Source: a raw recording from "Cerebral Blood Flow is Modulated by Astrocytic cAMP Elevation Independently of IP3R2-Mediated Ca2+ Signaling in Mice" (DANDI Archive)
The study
Astrocytes wrap the brain's blood vessels. The authors ask whether raising astrocytic cAMP changes vessel diameter, and whether this needs calcium release through the IP3 receptor type 2 (IP3R2). bPAC, a bacterial enzyme that makes cAMP under blue light, was expressed in mouse cortical astrocytes by AAV.

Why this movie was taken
It is one of many vessel recordings, from bPAC and control mice, given blue-light pulses; it was not chosen for what it shows. Female bPAC mouse, 12 weeks, ketamine-xylazine anaesthesia; the file's strain field names an Itpr2 mutant line, but the caption does not state the genotype. Somatosensory cortex from above, one-photon macroscope. Albumin-mScarlet labels plasma, so vessels are bright. Left: fluorescence. Right: smoothed change from the first 18 s (grey none, white brighter, black dimmer; -5% to +5%). Bright lines on both walls mean widening, dark lines narrowing, one of each movement. Clip 0 to 119.2 s, 150 frames, 0.8 s apart, each averaging 4 raw frames. Blue light 18.9 to 19.9 s; its leak may dim all vessels then. Sideways shifts corrected; broad brightness changes divided out. Slow even brightening can come from background bleaching. Scale not recorded.

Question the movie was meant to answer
Does the diameter of any surface vessel change after the blue-light pulse, and if so where, when and in which direction?

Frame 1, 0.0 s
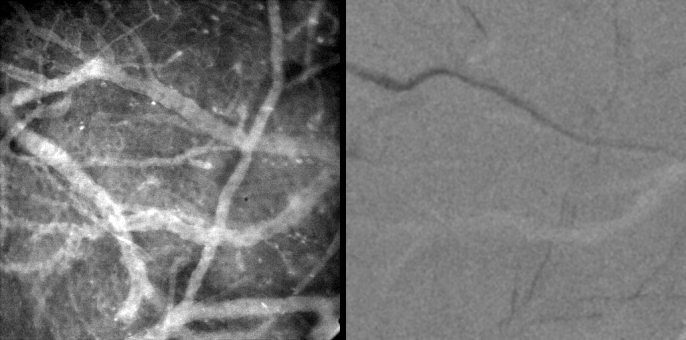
Plasma carrying albumin-mScarlet fills the pial vessels feeding and draining the somatosensory cortex. The straight, smooth-edged vessel crossing over the wider ones is probably an artery, and the broad vessels with confluent branches are probably veins, though flow direction cannot be read here. In arteries, smooth muscle tone sets diameter and so local blood flow; veins have little muscle and mostly follow changes in flow or pressure. Astrocytes, unlabelled here, cover the surface and send endfeet onto vessels. In this bPAC mouse, blue light should raise their cAMP, testing whether that alone alters arterial tone. The Itpr2 genotype is unstated, so I assume neither intact nor absent IP3R2 calcium release.

The network is now at rest, about 19 s before light, under ketamine-xylazine, and it is not perfectly still. One continuous strand along the upper broad vessel is dimmer than its baseline average, while the lower broad vessel is diffusely brighter across its lumen. Neither is a matched pair of wall lines, so I would guess at shifting plasma and red-cell streams, with slight movement or focus change also possible. Faint dark lines along the lower part of the probable artery could be small spontaneous tone changes. These fluctuations set the background a light response must exceed.

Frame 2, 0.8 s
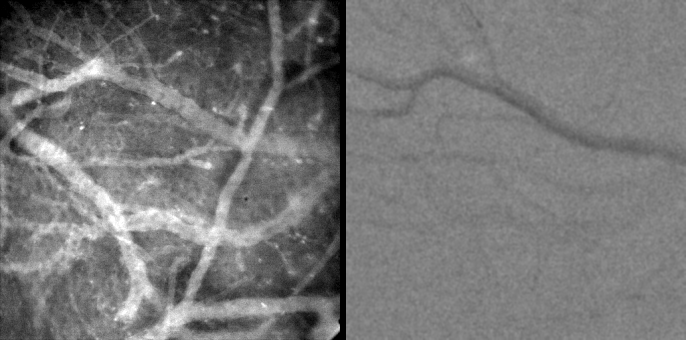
The vessels are still at rest, and what fluctuates is mainly the signal inside the broad, probably venous vessels rather than their width. In the upper one, the dim strand has broadened into a band across much of the lumen along its right-hand stretch, while a small branch near its left end has dimmed too. The lower broad vessel has lost its diffuse brightness. No bright line accompanies the dim band, which argues against a simple sideways shift, and without paired wall lines there is no clear narrowing. Red cells exclude labelled albumin and their haemoglobin absorbs light, so a passing rise in local haematocrit could explain the dimming; tributary streams often run side by side in veins. Pulsation or focus change remains possible.

The faint dark lines along the probable artery have weakened within 0.8 s, and its width recovers by about 1% along its upper and lower stretches alike. A change shared by the whole artery argues against sideways movement and for a small fluctuation in pressure or tone. The speed favours a pressure pulse over smooth muscle.

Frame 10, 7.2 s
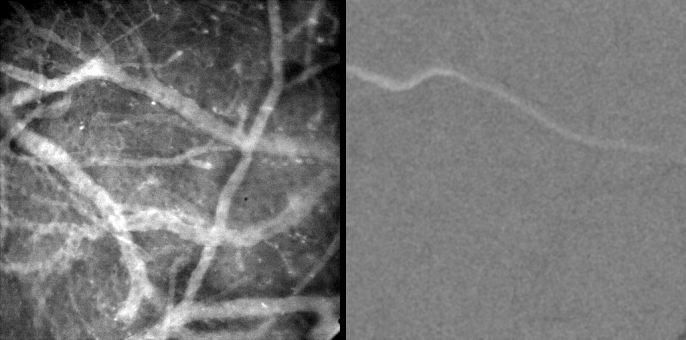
The upper broad vessel is carrying separate streams from its tributaries, and their contents keep changing. Its strand lost its dimness by about 3 s, dimmed again weakly, then brightened. At 6.4 s one tributary delivered a brighter stream and its neighbour a dimmer one, and the two ran side by side past their confluence; by 7.2 s the dim stream had faded and the bright one extended along most of the vessel.

Streams that stay separate after a junction are typical of laminar flow in veins, so this strengthens the venous identification and suggests, contrary to my first note, that flow direction can be read: from the confluence toward the crossing artery. Bright stretches probably carry more plasma and fewer red cells, dim ones the reverse, though the label cannot show haematocrit directly.

Fainter single dark lines in other vessels come and go. The probable artery shows no sustained paired wall lines: its width wavers by only 1 to 2% about a steady mean, so its resting tone is close to constant before the light.

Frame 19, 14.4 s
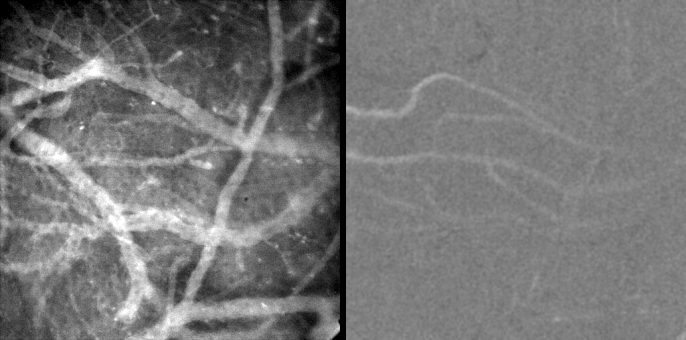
The vessels are still in their resting state, about 4.5 s before light, and the fluctuations now look coordinated across several drainage paths. The upper vein's bright stream came from its lower tributary at 8.0 s, a small side branch at 11.2 s, its upper tributary at 12.0 s, and the lower one again now. Faint thin lines below this vein brightened at 8.0 and 14.4 s, and some dimmed at 11.2 s; some have no clear vessel beneath them in the fluorescence.

This weakens my picture of independent plasma streams: a shared driver, perhaps breathing or heartbeat sampled too slowly, may alter flow, red-cell content or filling together. In the thinnest vessels, slight widening and brighter contents would look alike.

Near the lower probable artery, close parallel lines were dark at 8.0 s, bright at 11.2 s and gone by 12.0 s. The whole artery was about 1.5% narrower, then 2% wider, then back to average at those times, so the lines mark a real, brief arterial fluctuation in pressure or tone rather than sideways movement. A light response must exceed about 2% and outlast this flicker.

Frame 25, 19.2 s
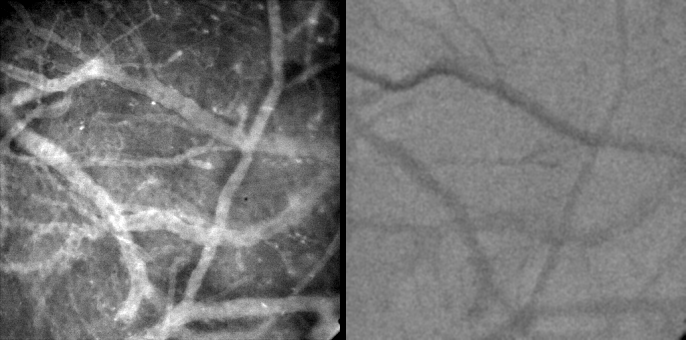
The 1 s blue pulse is now on, and where astrocytes express bPAC it should be starting cAMP synthesis, which this plasma label cannot show. The vessels give no clear diameter response. The probable artery, veins and small branches all dim together across their lumens within one 0.8 s frame, without paired wall lines. Narrowing would darken mainly the walls and should develop more slowly, so leaked blue light lowering vessel contrast is the likeliest cause.

The upper vein dims most although the lower one is brighter, so leak is probably not all of it. Its upper tributary had already darkened at 18.4 s, before light. The same sequence occurred at 15.2 to 16.0 s, with dimming spreading from tributary into vein, which supports flow from the confluence toward the crossing artery. The bright phases at 14.4 and 17.6 s, following those at 8.0 and 11.2 s, suggest a rhythm of about 3.2 s, probably breathing or heartbeat sampled too slowly. The artery must be judged after the light ends.

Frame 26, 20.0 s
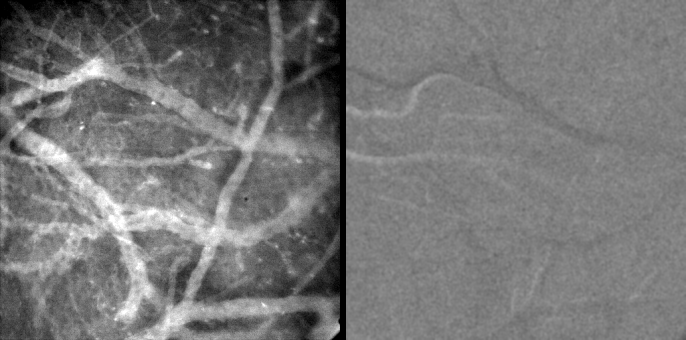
The vessels have dropped their shared dimming as the blue light ended, with the artery and lower vein nearly back to baseline within one frame. That rapid recovery supports leaked light rather than constriction, since smooth muscle would rarely contract and relax fully in under a second.

What remains looks like the resting rhythm. The upper vein's lower tributary sends a bright stream that hugs one side past the confluence, while its other side stays dim, as in the laminar streams before light. A thin branch below it, crossing the long diagonal vessel, brightens as a single line, as do fainter lines nearby. This comes 2.4 s after the start of the last bright phase, about one frame earlier than a 3.2 s rhythm predicts, so I would not call it a response.

Close bright lines beside the lower probable artery recall those at 11.2 s; they are not a matched pair along both its walls. The artery's width stays within its resting range, so any astrocytic cAMP signal has not yet visibly changed arterial diameter.

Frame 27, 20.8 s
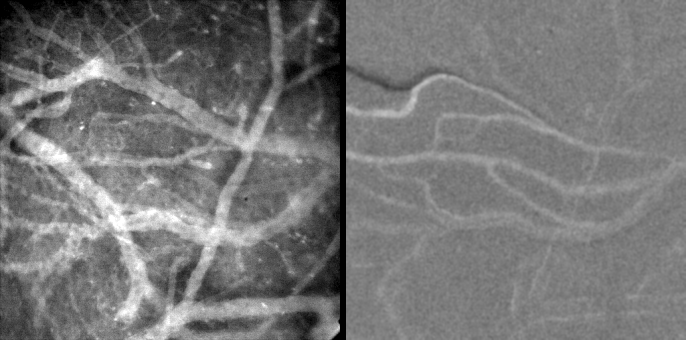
The venous drainage network brightens together, mainly as filled strands rather than paired wall lines, so its contents or filling are changing more clearly than its width. The upper vein, the lower vein's downstream stretch and several thin tributaries carry bright strands that converge beyond the crossing artery, supporting flow in that direction. Some strands have no clear vessel beneath them and are probably faint or deeper venules. The upper tributary darkens while its lower neighbour brightens, and the two lie side by side near the confluence, as unmixed streams would.

This comes 3.2 s after the bright phase at 17.6 s, so the brightening at 20.0 s was probably its leading edge, and the resting rhythm can explain its timing. Its extent might also reflect a surge of flow after light, but the artery shows only faint lines along its length and no clear widening: at about 2.5% it barely exceeds its resting fluctuation. The long diagonal broad vessel stays neutral, so it probably drains or supplies other tissue, and whether it is a vein stays open. A light response needs persistence beyond this cycle.

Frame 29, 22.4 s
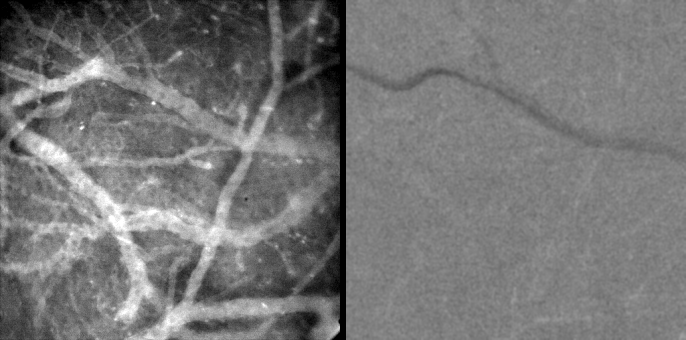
The bright venous content seen at 20.8 s has washed downstream and cleared, so it was a passing pulse rather than lasting dilation. By 21.6 s the thin tributaries have nearly emptied of it, while faint brightness lingers where the lower vein runs past the crossing artery; by 22.4 s that has gone too. In the upper vein, the dim stream from its upper tributary first hugs one side, then broadens and passes beyond the artery, with no paired wall lines. This ordered spread supports flow from the confluence toward and past the artery, probably of blood with more red cells and less plasma.

The dimming comes 3.2 s after that at 18.4 to 19.2 s and 6.4 s after that at 15.2 to 16.0 s, so the resting rhythm has continued through the light. This favours rhythm over a light-driven surge. About 2.5 s after the pulse ended, the artery shows only faint, unpaired lines, with no clear change in tone.

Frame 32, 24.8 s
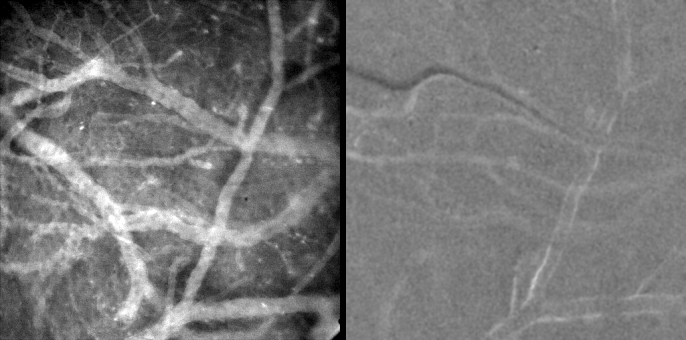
The probable artery now appears to be widening. From 23.2 s, about 3.3 s after the light ended, bright lines appear along its lower course; by 24.0 s they flank both walls of its middle stretch, and by 24.8 s they are stronger and reach higher, with the artery about 5% wider than before light. Bright lines on opposite walls argue against sideways movement, and three frames of growth outlast the resting flicker. One wall yields more than the other, but both move outward. The vessel joining the artery's lower end also gains lines along both edges, suggesting that it is arterial too, and the thin vessel beside the lower artery widens by about a tenth, so it is probably a small arteriole.

This delay and build-up suit smooth muscle relaxation, perhaps triggered by astrocytic cAMP; in neurons, bPAC's cAMP signal peaks about 1 s after a flash and halves in about 10 s (PMC8522238). But blue light alone can dilate surface arterioles in mice without any light-sensitive protein (PMC5290324), and this movie contains no control.

The upper vein again carries a dim stream beside a bright one, on the 3.2 s rhythm. Thin tributaries, however, stay bright at 24.8 s, when they had nearly cleared a cycle earlier, so increased inflow may be starting to reach them.

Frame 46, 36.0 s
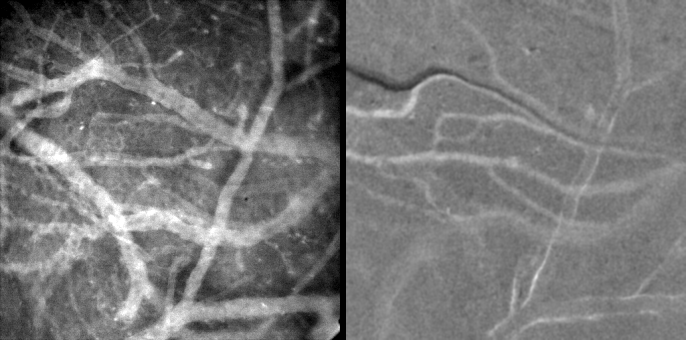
The arterial dilation peaks, drops sharply and then partly returns. By 28.8 to 30.4 s, about 9 to 10 s after the light ended, paired bright wall lines run along the whole artery and the vessel joined at its lower end, which are 7 to 11% wider than before light. Small arterioles join in: the side branch on the upper artery, another on the joined vessel, and the thin one beside the lower artery, which widens by about a fifth. Every stretch then narrows together, almost to resting width at 32.8 s, and rewidens to about two thirds of the peak by 36.0 s. So brief and shared a dip suggests an oscillation in tone or pressure riding on the relaxation, not steady recovery.

The long diagonal broad vessel also begins to widen, by about 1.7%, slowly and without that dip, as a vein following flow or pressure might.

The thin tributaries had nearly cleared by 26.4 s, so the increased inflow I suggested at 24.8 s is not supported. At 36.0 s they brighten abruptly as filled strands, including a small loop, as at 20.8 s, so this need not follow from dilation. The upper vein's dim stream is now sustained, but its tributary had been dimming since about 8 s, before the light.

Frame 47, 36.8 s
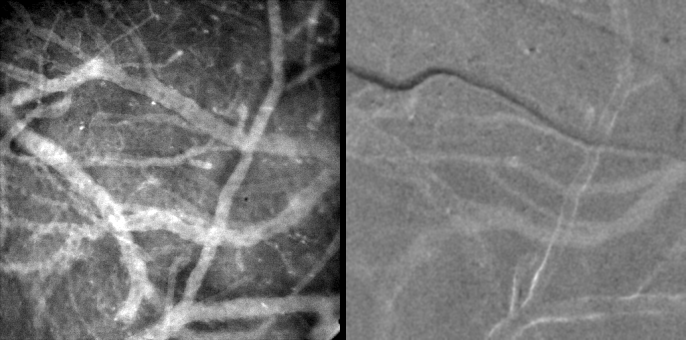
The drainage network is clearing another pulse of bright plasma while the artery stays partly dilated. Within 0.8 s, the thin tributaries and small loop lose most of their brightness, as does the lower tributary of the upper vein. The lower vein's stretch at and beyond the crossing artery instead brightens across its lumen. This handover repeats the wash-through of 20.8 to 22.4 s and supports flow toward and past the artery, so the abrupt brightening at 36.0 s was probably moving blood content rather than venous dilation.

The upper vein's dim stream remains after its bright neighbour has gone, and still runs past the artery. A sideways shift alone would not explain that; its tributary is probably still delivering relatively more red cells.

About 17 s after the light, paired bright lines hold almost unchanged on the lower artery and the vessel joined to it. Because they persist while venous contents turn over, they more likely mark residual smooth muscle relaxation than pulsation.

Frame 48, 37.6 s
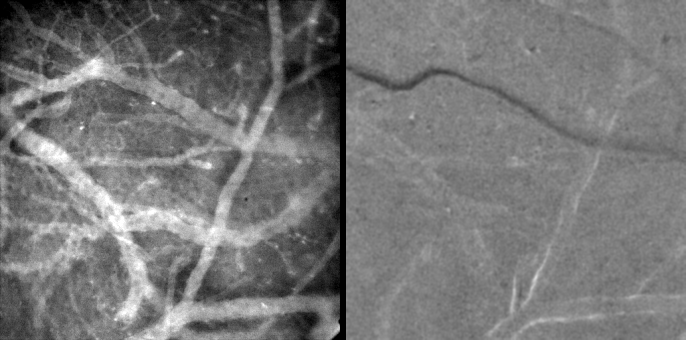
The pulse of bright plasma has now washed out of the drainage network. Within 0.8 s the lower vein's stretch past the crossing artery has returned almost to baseline, and the thin tributaries have faded further. This completes the sequence from tributaries to downstream vein, and such rapid clearing fits moving blood content better than venous dilation. The upper vein keeps its dim stream, which spreads more diffusely past the artery, probably as streams mix.

The artery stays dilated about 18 s after light, though slightly less than at 36.8 s. Its middle and lower stretches and the joined vessel remain 5 to 7% wider than before light, its topmost stretch only about 2%. The line looks stronger on one wall of the upper-middle stretch and on the opposite wall of the lower stretch, but the widths show that these are unequal wall movements within a real widening, not a sideways shift. Smooth muscle is therefore still partly relaxed, less so toward the top.

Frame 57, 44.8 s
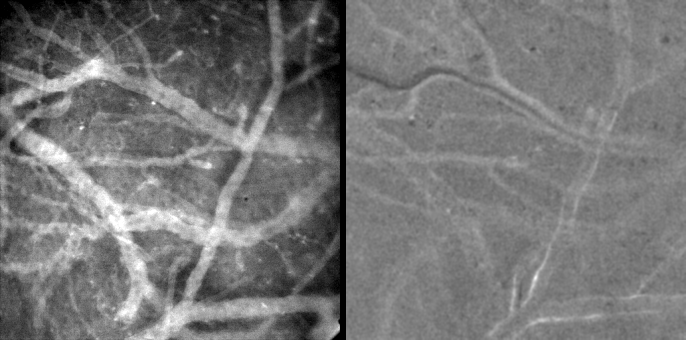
The artery is still clearly dilated 20 to 25 s after the light, so its smooth muscle has not regained full tone. It narrows to about 3% above resting width at 40.8 s, then rewidens to 6 to 7% from 42.4 to 44.0 s along all its stretches and the joined vessel, and eases slightly by 44.8 s. This repeats the dip of 32.8 s and suggests that tone or pressure oscillates while the relaxation holds, rather than a second response.

The long diagonal broad vessel has kept widening, to about 2.5%, with both walls moving outward. It lags the artery's peak by more than 10 s and ignores the artery's dips, so it is probably a vein distending slowly with altered flow or pressure.

The upper vein now carries three streams. A side branch delivers bright blood along one side at 38.4 s and again later, the lower tributary supplies the opposite side, and by 44.8 s both flank the dim core. Because these bright lines trace back to tributaries, they mark unmixed blood, not venous widening. Thin tributaries brighten and fade repeatedly, so their pulsing continues without showing a sustained rise in inflow.

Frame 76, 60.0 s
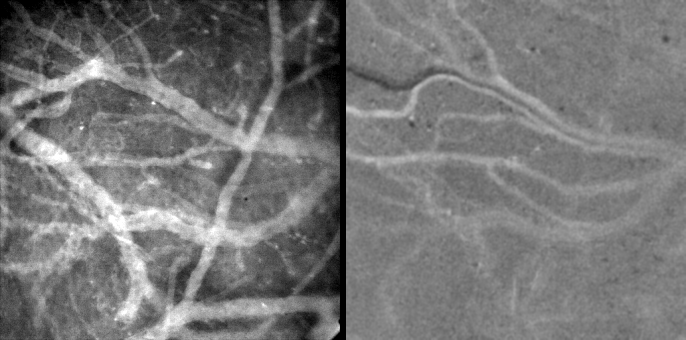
The artery holds its dilation until about 50 s and then regains its tone quickly. Its width is still more than 5% above resting at 50.4 s but within 1% by 52.0 s, about 32 s after the light, and the joined vessel narrows with it. No dark lines replace the bright ones, so smooth muscle has probably returned the artery to its resting width without overshooting into constriction; a residual 2% persists on its lower course. Shared narrowing within two frames fits a common recovery of tone or fall in pressure.

The long diagonal vessel is still about 2% wider from 52 to 57 s, after the artery has narrowed, and only then begins to shrink. So late a recovery suits a passive, probably venous wall.

The drainage network nearly clears at 55.2 s, then refills with bright plasma, strongly by 60.0 s, when filled strands converge beyond the artery. Since this pulse arrives after the artery has narrowed, it need not reflect dilation; it is probably another change in blood content or filling. The upper vein's dim core persists throughout, even without bright neighbours, so its upper tributary probably still delivers blood relatively rich in red cells, a shift that began before the light.

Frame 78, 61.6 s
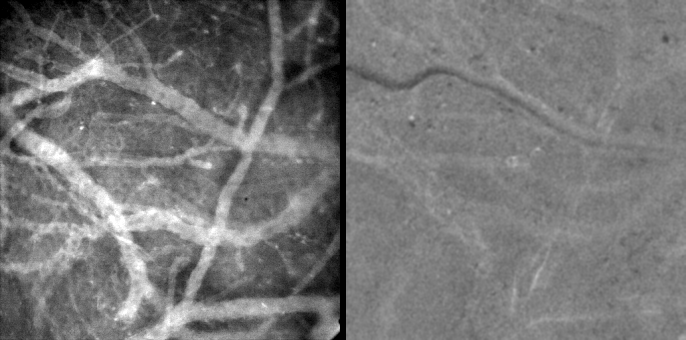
The drainage network has cleared the bright plasma that filled it at 60.0 s, so that surge was a passing change in blood content or filling, not venous widening. The thin tributaries and the upper vein's lower tributary faded first, by 60.8 s, while the lower vein's curved stretch past the artery held or brightened and the stream from that lower tributary still ran in the upper vein. By 61.6 s these too were nearly back to baseline. This tributary-to-trunk order again supports flow toward and past the artery.

The upper vein's dim core outlasts both bright neighbours, with only the side branch's stream lingering beside it, so its upper tributary is probably still delivering blood with relatively more red cells.

The artery gains short, faint lines on both walls just above the upper vein, plus mainly one-sided lines on its lower course and the joined vessel. It is about 2.6% wider on average, slightly beyond its resting flicker, so about 42 s after the light this is more likely a small pressure or tone fluctuation than movement; one frame cannot show whether it lasts.

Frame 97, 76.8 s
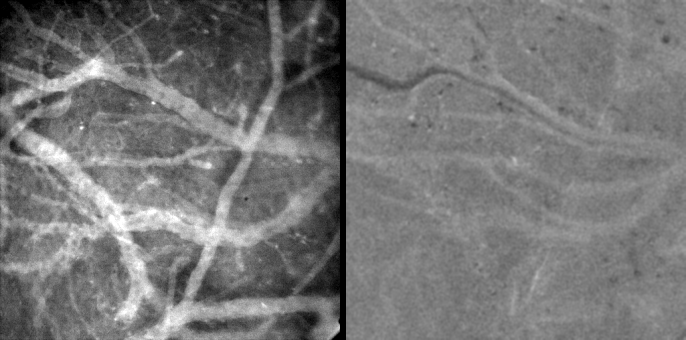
The artery stays near its resting tone from about 44 to 57 s after the light, with one brief widening rather than a renewed dilation. The lines on its lower course and the joined vessel vanish by 64.0 s, return strongly at 68.0 to 68.8 s, fade, and partly return on the lower artery by 76.8 s. Of the two close lines there, one follows a single arterial wall and the other the thin neighbouring arteriole. At 68.0 to 68.8 s the artery and joined vessel are about 3% wider along their whole lengths, so this is a real but short change in arterial pressure or tone, not sideways movement. The long diagonal vessel has meanwhile almost returned to its resting width.

In the upper vein, the side branch now supplies a bright stream in nearly every sampled frame, while the lower tributary's stream and the lower vein brighten and fade. Bright blood again flanks the dim core, which stays darkest within its upper tributary. This supports lasting differences in red-cell content between tributaries, although background bleaching may contribute to the slow brightening.

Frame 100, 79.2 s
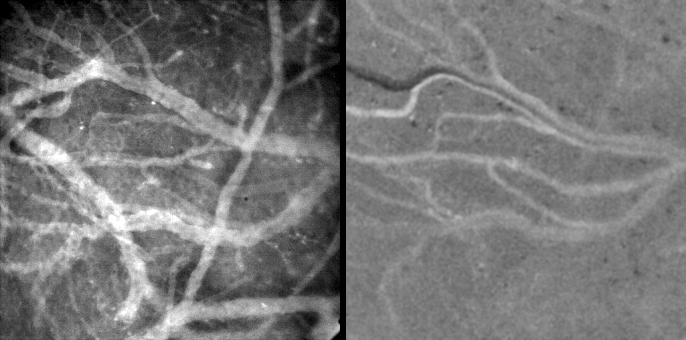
The drainage network refills with bright plasma from its tributaries. At 77.6 s it is almost clear; by 78.4 s the thin vessels and the upper vein's lower tributary brighten, and by 79.2 s all are strongly filled, including fine connecting venules, while the lower vein follows more diffusely. Brightening along whole lumens in under 2 s fits moving blood content or slight filling of small venules better than active widening, since venules have little muscle. The upper vein's dim core again runs between bright streams, darkest in its own tributary, so the tributaries still carry unlike blood.

The artery shows no lasting dilation about 59 s after the light. Faint lines on its upper stretch, lower course and joined vessel mark a widening of about 2.5% at 77.6 s, gone by 79.2 s. It peaks when the veins are clear and vanishes as these fill, so one rhythm, probably breathing or heartbeat sampled too slowly, may drive both. Because the whole artery widens and narrows together, a pressure pulse explains it better than movement.

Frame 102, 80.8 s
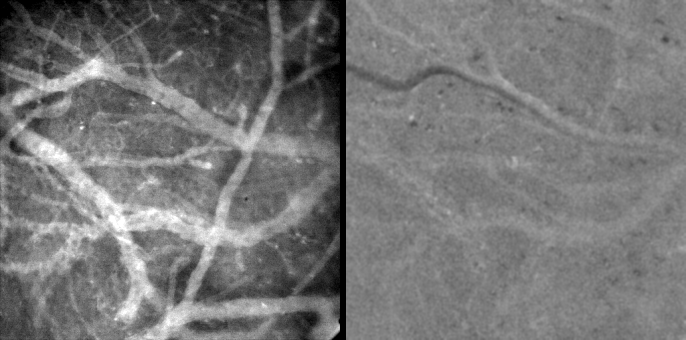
The drainage network clears its bright plasma again, in the same tributary-to-trunk order as before. By 80.0 s the thin tributaries, their connecting venule and the upper vein's lower tributary have lost most of their brightness, while the lower vein's stretch past the artery still carries a broad bright column. By 80.8 s that column too is faint. Full lumens brightening and clearing within about 2.4 s fits passing blood content or slight filling, not lasting venous widening.

The upper vein's dim core outlasts its lower neighbour's stream and now runs beside only the side branch's bright stream, so its upper tributary is still probably delivering blood richer in red cells.

The artery shows no renewed dilation about 61 s after the light, only a faint, mainly single line on its upper stretch. Its lower-course lines have not returned as the veins cleared, which weakens the alternation with venous filling I proposed at 79.2 s.

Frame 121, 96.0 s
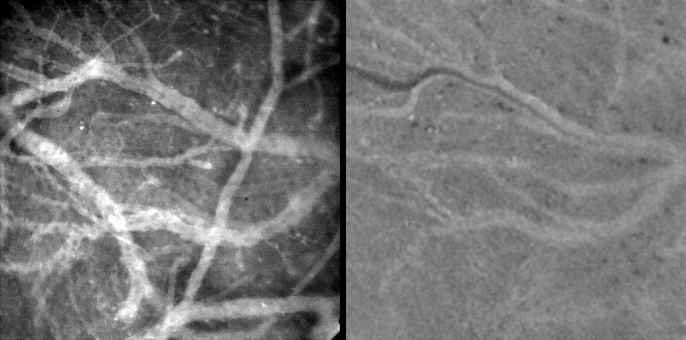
The artery keeps roughly its resting tone from about 61 to 76 s after the light. At 88.0 to 91.2 s its lower course gains one wall line beside a line on the thin neighbouring arteriole, and the joined vessel gains a line on one edge; these nearly vanish by 93.6 s. The artery is 2 to 3% wider from 88.8 to 92.0 s, resembling the fluctuation at 68.8 s, so this is probably a small, slow change in pressure or tone rather than movement or a second light response.

The drainage network fills by 83.2 s, fades by 85.6 s, and is filled again at 93.6 and 96.0 s. A strict 3.2 s rhythm would make 85.6 s as bright as 79.2 s, so my assumed period now looks too regular, perhaps because breathing or heart rate drifts.

In the upper vein, bright streams from the lower tributary and side branch again flank the dim core. Their strength varies while the core persists, which supports a lasting difference in the upper tributary's blood, probably higher red-cell content, over widening of the vein.

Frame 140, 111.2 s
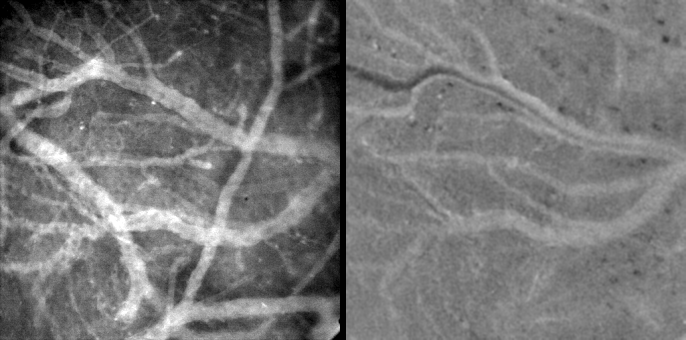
The artery holds near its resting tone from about 76 to 91 s after the light, broken by two brief widenings. At 98.4 to 100.8 s its lower course gains a wall line beside one on the thin neighbouring arteriole, the joined vessel gains an edge line, and the upper stretch shows a line on one side. The artery widens on average to 4% at 100.0 s, nearly half its earlier peak, is close to resting by 104.0 s, and widens by 3% again at 105.6 s. Because all stretches change together, these are probably spontaneous pressure or tone fluctuations; they last seconds, unlike the sustained dilation. At 98.4 s the widening coincides with strong venous filling, so the alternation I proposed at 79.2 s does not hold.

The drainage network fills strongly at 98.4 s and again at 111.2 s, with weaker phases between. At 106.4 to 108.8 s the lower vein keeps a broad, diffuse brightness while its tributaries fade, either late wash-through or slow bleaching drift.

The upper vein's dim core outlasts the arterial dilation by about a minute, so it probably reflects a lasting difference in its tributary's blood, perhaps red-cell content. Its tributary was already dimming before the pulse, so I would not attribute it to the light.

